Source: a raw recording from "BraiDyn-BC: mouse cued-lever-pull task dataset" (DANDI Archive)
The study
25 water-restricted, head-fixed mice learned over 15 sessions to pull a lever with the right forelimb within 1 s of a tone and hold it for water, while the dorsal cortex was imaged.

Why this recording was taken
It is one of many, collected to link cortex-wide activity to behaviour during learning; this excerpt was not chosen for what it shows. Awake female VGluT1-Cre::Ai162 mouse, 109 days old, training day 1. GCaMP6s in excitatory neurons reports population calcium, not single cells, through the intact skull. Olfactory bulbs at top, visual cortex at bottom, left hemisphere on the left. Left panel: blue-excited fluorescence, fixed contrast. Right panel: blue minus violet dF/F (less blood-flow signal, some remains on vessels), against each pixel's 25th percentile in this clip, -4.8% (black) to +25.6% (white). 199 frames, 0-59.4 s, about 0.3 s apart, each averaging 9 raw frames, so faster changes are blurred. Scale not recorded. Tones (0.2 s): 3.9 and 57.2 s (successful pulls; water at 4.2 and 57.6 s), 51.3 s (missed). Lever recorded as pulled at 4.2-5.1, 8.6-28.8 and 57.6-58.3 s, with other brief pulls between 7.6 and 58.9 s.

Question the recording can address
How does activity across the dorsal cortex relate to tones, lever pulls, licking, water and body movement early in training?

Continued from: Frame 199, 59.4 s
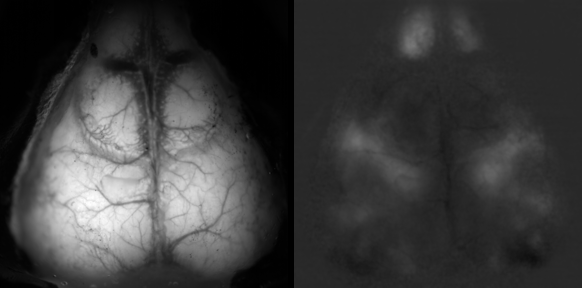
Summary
Excitatory neurons across the dorsal cortex take in calcium when they fire, and GCaMP6s reports their pooled activity. In this mouse the cortex moved through brief, mostly bilateral states that followed pulls, licks and body movement more than tones.

- Rewarded trials: At 4.5 s and 57.9-58.2 s, with pull and licks, somatosensory and lateral frontal cortex became active together. Somatosensory areas outlasted frontal ones, and the olfactory bulbs rose about 1.5 s after water.
- Untoned bouts: Limb and trunk somatosensory areas led at 7.8, 27.6, 30.6, 33.0, 39.9, 42.3 and 45.6 s, and visual and posterolateral cortex often outlasted them. The last four began within about 0.3 s of brief pulls; those at 27.6 and 30.6 s had no new pull. Pulls at 36.9 and 40.7 s brought little.
- Long pull (8.6-28.8 s): Activity waxed and waned, with a visual bout at 13.8-15 s and quiet at 26.1 s as body movement fell.
- Late opposed state: At 48-49, 50.4-51.3 and 54.3-57.3 s, with the mouse fairly still, lateral frontal cortex was active while somatosensory or visual cortex was suppressed. A bilateral visual surge at 54.0 s came between episodes.

Blood and movement signals probably exaggerate some fast rises and deep dips; vessels flashed at 4.2-4.5, 39.9, 51.9 and 57.6-57.9 s, with lick contacts.

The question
The movie answers this partly. Pulls were usually followed by bilateral somatosensory activity, without the left bias expected from a right-forelimb command, and somatosensory activity rose with body movement. The cortex changed little in the first 0.6 s after the missed tone; frontal and somatosensory areas rose only with the lick contact at 51.9 s and the movement after it, so neither pull nor water is required for wide recruitment. Lever holding did not sustain activity (26.1 s), and strong bouts arose without tone or new pull (27.6, 30.6 s). Movement and arousal therefore probably dominate, as in another mouse task (PMC8324299). Tone, pull, lick and water fall too close together on rewarded trials to separate, body movement is known only as 2 s averages, and three tones in one session cannot establish learning effects.

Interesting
1. Frontal-posterior opposition. Lateral frontal cortex was active while posterior areas fell below reference, before both late tones. No lick contact occurred during it, and body movement was about half the session mean. The pattern also appeared, briefly, in a later session of this mouse and in another mouse, again at lower movement. It could be expectant stillness, jaw movement that misses the sensor, or loss of movement-linked drive to sensory cortex. I am fairly sure of the pattern and its link to stillness, unsure of its cause. Face video, pupil records and frontal silencing would test it.

2. Synchronous visual surge, then suppression. Both visual cortices surged at 54.0 s, and suppression followed by 54.9 s, spreading most on the right, where the surge was larger; its depth is hidden by the display floor. Eye movement or a spontaneous burst could start it, with inhibition or blood inflow after. Confidence is low, since the fall outpaced GCaMP6s decay and the event happened once. Eye video, electrodes and separate violet traces would help.

3. Bulbs mostly together, rarely apart. The two bulbs rose and fell together, the left by nearly twice as much, and partly with the cortex. Only at about 10.5 and 12.6-12.9 s did the left fall while the right stayed up. Uneven nasal airflow could drive this, or blood and movement signals. Confidence is moderate for the split, low for the cause. Airflow recording at each nostril, with motion control, would test it.

